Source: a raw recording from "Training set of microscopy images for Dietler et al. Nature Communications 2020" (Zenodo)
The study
The authors gathered phase-contrast images of live budding yeast (Saccharomyces cerevisiae, W303 background) to train YeaZ, a neural network that outlines cells. The collection includes normally growing cells, cell-cycle-arrested mutants and DNA-damaged cells, so that the training images cover varied appearances. Per the paper's general methods, cells grew in CellASIC microfluidic chips in synthetic complete medium with glucose, galactose or raffinose, and were imaged with a 60x objective and an Orca-Flash4.0 camera.

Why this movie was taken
It is one recording of many in that training set, not chosen to show a particular event. Its genotype, sugar, treatment and any stimulus times are not recorded, and there is no designated control. It has one greyscale panel, phase contrast, with no fluorescent marker; bright rims around cells are phase halos. The field is 256 x 256 pixels, about 0.108 µm per pixel (inferred), so about 28 µm across, cropped by the authors from a larger image. There are 30 frames, inferred to be in time order; the frame interval, its evenness and the real start and end times are unknown. Contrast is fixed throughout and frames were not registered, so drift or focus shifts may remain.
Question the movie can be used to answer: what, if anything, changes in the number, size, shape, position and internal appearance of the cells over the 30 frames?

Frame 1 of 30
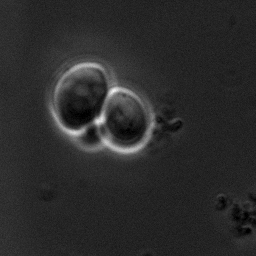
Budding yeast multiply by asymmetric division: a mother picks a site at its cortex, the GTPase Cdc42 polarises actin cables and secretion there, and new wall and membrane are built into a bud while the mother stays nearly constant in size. The bud then receives a nucleus and organelles, and cytokinesis and septum digestion free it as a daughter that must usually grow before budding itself. The rigid glucan-chitin wall, inflated by turgor, gives each cell its smooth ovoid outline. With no known treatment or genotype, the recording simply asks whether these cells grow, bud and divide normally, arrest, or change shape.

At the start, two large ovoid cells, roughly 5–6 by 7 µm, press against each other, and a much smaller body about 2 µm across sits in the notch between them. It is probably a young bud, which would put its mother past G1 commitment, but the frame does not show which cell bears it. Both large cells are intact and phase-dark, as expected for dense, living cytoplasm, with uneven interiors in which the paler patches may be vacuole; nuclei cannot be identified without a marker. The irregular dark material beside the pair and farther off lacks the outline of yeast cells and is probably debris.

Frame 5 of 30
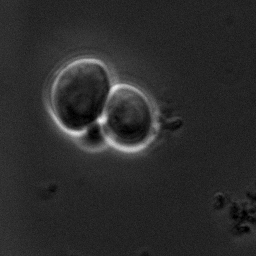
Both large cells are enlarging slowly over most of their surface, while the small body between them changes too little to call. By frame 5 the left cell gains roughly 0.5–0.6 µm across and the right cell only about 0.3 µm. Their outer edges move apart, and the right-hand cell advances into the neighbouring debris, which whole-field drift alone cannot explain; a slight focus change could still exaggerate the gain.

Broad enlargement with a smooth outline suggests depolarised growth, in which wall and membrane are added all around the cortex as turgor stretches the wall. Yeast blocked from budding grow isotropically in this way (PMC6303054), and so do cells in G1, though swelling by water uptake is also possible here. In a normally budding yeast, most growth would instead go into the bud, so the small body's near-constancy weakens my reading of it as an actively growing bud. It could be a stalled bud or a small separate cell.

Paler and darker patches rearrange inside both cells, probably vacuole and organelle movement. No new bud or division is visible.

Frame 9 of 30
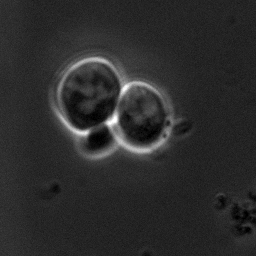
The small body is now clearly enlarging, which revives the view that it is a growing bud. Its dark interior widens from about 1.7 to 2.6 µm, mostly after frame 7, and its free edge pushes outward from the notch. This corrects my earlier suspicion that it had stalled. It meets the left cell without a bright rim between them, whereas a bright border separates it from the right cell, so the left cell is probably the mother, though the neck is not resolved. Its uniformly dark interior fits dense cytoplasm with little visible vacuole.

Bud growth usually concentrates secretion in the bud, yet the left cell also widens by roughly 0.6 µm and becomes rounder, and the right cell gains about 0.3 µm. Mother and neighbour thus seem still to be expanding, through wall synthesis or swelling. The right cell advances against adjacent debris farther than the field drifts.

Paler patches become more distinct in both large cells, probably lobed vacuoles rearranging, although a focus change could sharpen them. No division is visible.

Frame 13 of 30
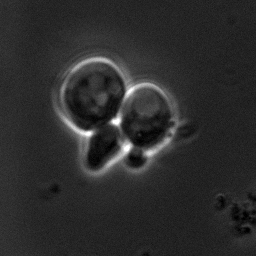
The right-hand cell has now committed to division: it polarises growth to one site and pushes out a bud. Its wall first draws into a point at the pole away from its contact with the left cell by frames 10–11, a small knob protrudes by frame 12, and a rounded bud about 2 µm across sits on a narrow base by frame 13. Local Cdc42-driven secretion within a septin ring is the known mechanism. The cell's earlier broad enlargement was therefore growth before Start, in an ordinary G1 or in a G1 hold that has since been lifted. Many cells in two companion fields, probably from the same recording, also bud at frames 10–13 and none clearly does so earlier, which makes a shared release plausible, though no treatment is recorded.

The older bud lengthens from roughly 3 to 5 µm but widens much less, tapering to a tip, so its secretion is probably still concentrated apically. Dark continuity with the left cell strengthens that parentage. The left mother barely widens now and the right gains only about 0.3 µm, suggesting growth has shifted into the buds.

In the right cell, a pale, probably vacuolar body lies opposite the bud, leaving dense cytoplasm facing it. The left cell's pale compartments change from frame to frame, perhaps by fusion, fission or movement through focus.

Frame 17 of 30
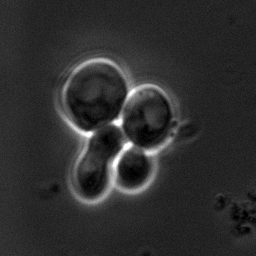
Both mothers are now putting their growth into their buds: neither large cell enlarges at all, while both buds gain volume steadily through the interval. The right cell's bud widens from about 2 to 3.3 µm. It is close to round at first and slightly longer than wide by frame 17, so its secretion is probably still biased toward the tip rather than spread evenly. Its base remains narrow.

The older bud lengthens from about 5 to 8 µm. Its formerly tapered tip swells into a lobe about 3.3 µm wide, leaving a broad waist behind it. That waist is still about 3 µm across, far wider than the narrow neck of the neighbouring bud, no bright septum crosses it, and dark cytoplasm runs through it. I therefore read one elongated bud rather than a daughter with its own bud, though the latter remains possible. The left mother's halt in growth while this structure extends also fits its being that mother's bud. In other work, the switch from apical to isotropic growth needs Clb2-Cdk1 and is inhibited by Swe1 (PMC2876151), so a delayed switch could give such a shape; the cause here is unknown.

A pale, probably vacuolar patch appears in the elongated bud, possibly inherited from its mother. The right mother's vacuole shifts sideways, so its earlier position opposite the bud was not fixed. Neither bud visibly separates.

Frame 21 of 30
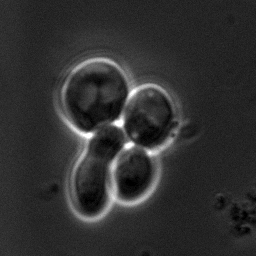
The two budded units still direct growth outward while both large cells hold nearly constant size. The lower lobe beside the left cell pushes its tip about 1.8 µm farther without measurably widening, so insertion of new wall and membrane remains biased toward the tip. Its advance falls over the last two steps, from about 0.6 to 0.2 µm per frame, perhaps the beginning of a slowdown. The right cell's bud gains about 1.4 µm in length but only about 0.4 µm in width, becoming clearly ovoid, so its growth is apically biased as well.

The upper lobe stays near 3.5 µm, and in frame 21 a faint curved border lies between it and the lower lobe. A septum there would make the original small body a daughter carrying its own bud. The border is a single-frame contrast between darker and paler cytoplasm, however, and the waist remains about 3 µm broad, so one elongated bud is still the likelier reading. No separation is visible.

The left cell's pale compartments go from one large patch to two lobes, probably vacuolar remodelling or rotation. A paler area now enters the right bud's neck side, perhaps an inherited vacuole.

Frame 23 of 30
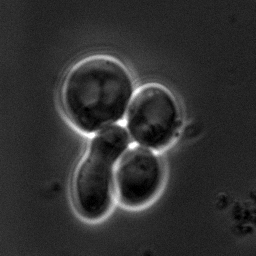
The left mother starts to grow again just as its outgrowth stops lengthening. After holding its size through the budded period, it widens by about 0.3–0.4 µm along every axis in two frames, far more than field drift, with a smooth outline that points to wall growth all around the cortex or to swelling. The elongated structure beside it advances its tip by only about 0.3 µm without clear widening. This exchange is what would be expected if the mother has finished its budded phase and returned to depolarised growth, and it favours the structure being that mother's bud. Cytokinesis itself is not visible, and a delayed cell whose growth has depolarised could behave the same way.

The right cell's bud has begun to round out. Its width and length each increase by about 0.5–0.6 µm, so secretion is probably spreading from the tip over more of its surface, as in the usual apical-to-isotropic switch. Its own mother stays constant.

Dark cytoplasm runs through the waist of the elongated structure with no persistent border, so one elongated bud again seems likelier than a budded daughter.

The left mother keeps its paired pale compartments, while the right mother's probable vacuole rounds up and a small bright granule shifts and fades, consistent with organelle motion or focus. No bud separates.

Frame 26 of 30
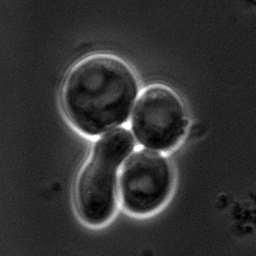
Both the left mother and the right cell's bud are growing. The left mother widens by about 0.5 µm along every axis, a steady gain from frame to frame that a focus change would not produce, so its renewed growth all around the cortex continues, with swelling as the alternative. The right bud widens and lengthens by about 0.5 µm, so it approaches round, as expected if secretion is now spread over its surface. Its mother gains a little, perhaps 0.1–0.2 µm.

The elongated structure has nearly stopped lengthening: most of its tip's advance matches the shift of its base. Its lower lobe instead widens by about 0.2 µm, a first hint that its remaining growth is no longer confined to the tip. Completed bud growth or a checkpoint-type delay would look alike without a nuclear marker. Dark cytoplasm still runs through its waist, with no septum, which again favours one elongated bud.

A compact pale body appears within the right bud by frame 24 and persists, larger, to frame 26. It is probably vacuole inherited from the mother and fusing there. Vacuoles normally enter small buds, whereas nuclei arrive when buds are nearly full size (PMC8627559), so a nucleus cannot be excluded. The left mother's paired compartments give way to several lobes at frame 26, suggesting vacuole fission or rotation. Neither bud visibly separates.

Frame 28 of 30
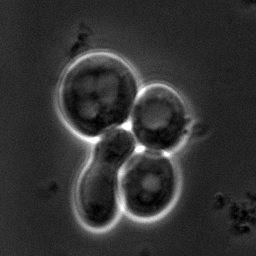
The left mother keeps enlarging and the right mother's bud keeps expanding. The left cell gains another 0.4–0.5 µm along every axis, continuing a rise too steady for focus to explain. Renewed depolarised wall growth is the likely process, with swelling an alternative. Either a G1 cell that has finished division or a delayed budded cell could grow this way. The right mother is now widening too, by about 0.2 µm.

The right bud widens and lengthens by about 0.4 µm each, consistent with isotropic secretion. A pale band with a thin dark line becomes clearer at its neck; this could be a forming septum or overlapping walls, but the bud remains attached. Its irregular pale body rounds up beside a smaller one, and its mother's large pale body becomes sharper, as vacuoles do when they fuse or fill.

The elongated structure hardly lengthens: its tip advances about 0.3 µm, but its base is carried along by nearly as much as the left mother swells against it. Its lower lobe widens by about 0.2 µm, so its slow growth is now mainly in girth. Its upper lobe again looks darker than the lower, but no clear septum separates them, leaving its identity open.

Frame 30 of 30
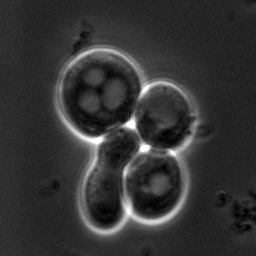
Growth is now shared across most of the cluster. The left mother gains about 0.4 µm in both axes, as renewed wall growth all around its cortex would produce, though swelling remains possible. The right bud adds only about 0.2–0.3 µm in each direction, a little less than before but still even over its surface, as isotropic secretion would give. Its mother widens by perhaps 0.2 µm. The elongated structure's tip advances by about as little and its lower lobe does not widen.

The left mother's vacuolar lobes resolve into three rounded compartments, consistent with fission or rotation into focus, while the right mother's large vacuole loses its round outline. In the right bud, the two pale bodies are replaced by one larger, lobed body, possibly through fusion.

The pale band persists at the right bud's neck, and a similar line marks the left mother's contact with the elongated structure. Both could be septa or overlapping walls, so cytokinesis is unproven. The movie ends with one clear new bud and four attached bodies, the two mothers and their outgrowths, with no visible separation.

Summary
Budding yeast grow by directing secretion and wall synthesis to chosen parts of the cortex, against turgor, and budding concentrates that growth in the daughter. Both large cells first enlarged all around (frames 1–9), probably by depolarised growth, though swelling is possible. The small body in the notch, probably the left cell's bud, began clear expansion after frame 7. The right cell polarised at frames 10–11 and carried a rounded bud by frame 13. Growth then moved into the outgrowths, while the left mother held its size from about frame 9 to 20 and the right mother from about 13 to 24. The left outgrowth extended into a two-lobed structure about 11 µm long and slowed from about frame 20. The right bud elongated, then rounded from about frame 22, consistent with a shift from apical to isotropic growth. The left mother began enlarging again at frames 21–22, as its outgrowth stopped lengthening, and the right mother followed modestly from about frame 25. Probable vacuoles remodelled throughout and appeared in the right bud. No daughter visibly separated, and genotype and treatment remain unknown.

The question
The movie answers this partly. Growth and shape change are clear: one new bud arises (frames 10–13), so three visible bodies become four, or five if the two-lobed structure is a daughter with its own bud. The left mother widens from roughly 5 to 6 to 8.4 µm (frames 1, 9, 30), nearly all of it before frame 9 and after frame 20; the right mother enlarges less. The left outgrowth becomes long and waisted (frames 9–21) and its lower lobe later thickens by about 0.5 µm (frames 23–28), while the right bud becomes nearly round (frames 21–30). The growing cells push apart but stay in contact, with some field drift. Pale compartments become rounder and more distinct (frames 26–30), partly perhaps through focus. Cytokinesis, definite parentage and growth rates per hour remain unresolved.

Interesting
1. The left outgrowth is long and waisted while its neighbour's bud rounds up in the same chamber. It could be one bud with prolonged apical growth, for example under Swe1 restraint of the Clb2-Cdk1 switch (PMC2876151), or a budded daughter. I am sure of the shape and favour one bud, because the waist is about 3 µm broad, far wider than the neighbour's neck, and the left mother stopped growing while it extended. Septin, nuclear and membrane markers would separate these, and deleting SWE1 would test the mechanism.

2. The right bud reaches about its mother's size without visible separation. This could reflect a mitotic or septation delay, or finished cytokinesis with the cells still touching; the mother's late enlargement slightly favours the latter. Confidence in a delay is low. A spindle or nuclear marker, Myo1 and photobleaching of cytosolic GFP across the neck would tell.

3. The left mother grows, pauses and grows again, the second rise running without a break from frames 21–22 to 30, while many cells in companion fields, probably of the same recording, bud at frames 10–13. A G1 hold, a shared release and a return to G1 would explain this, since cells kept from budding grow isotropically (PMC6303054); growth during a delay or vacuolar swelling could mimic the second rise. I am confident of the enlargement but not its cause. Vph1-GFP, a Whi5 reporter and dry-mass imaging would distinguish them.

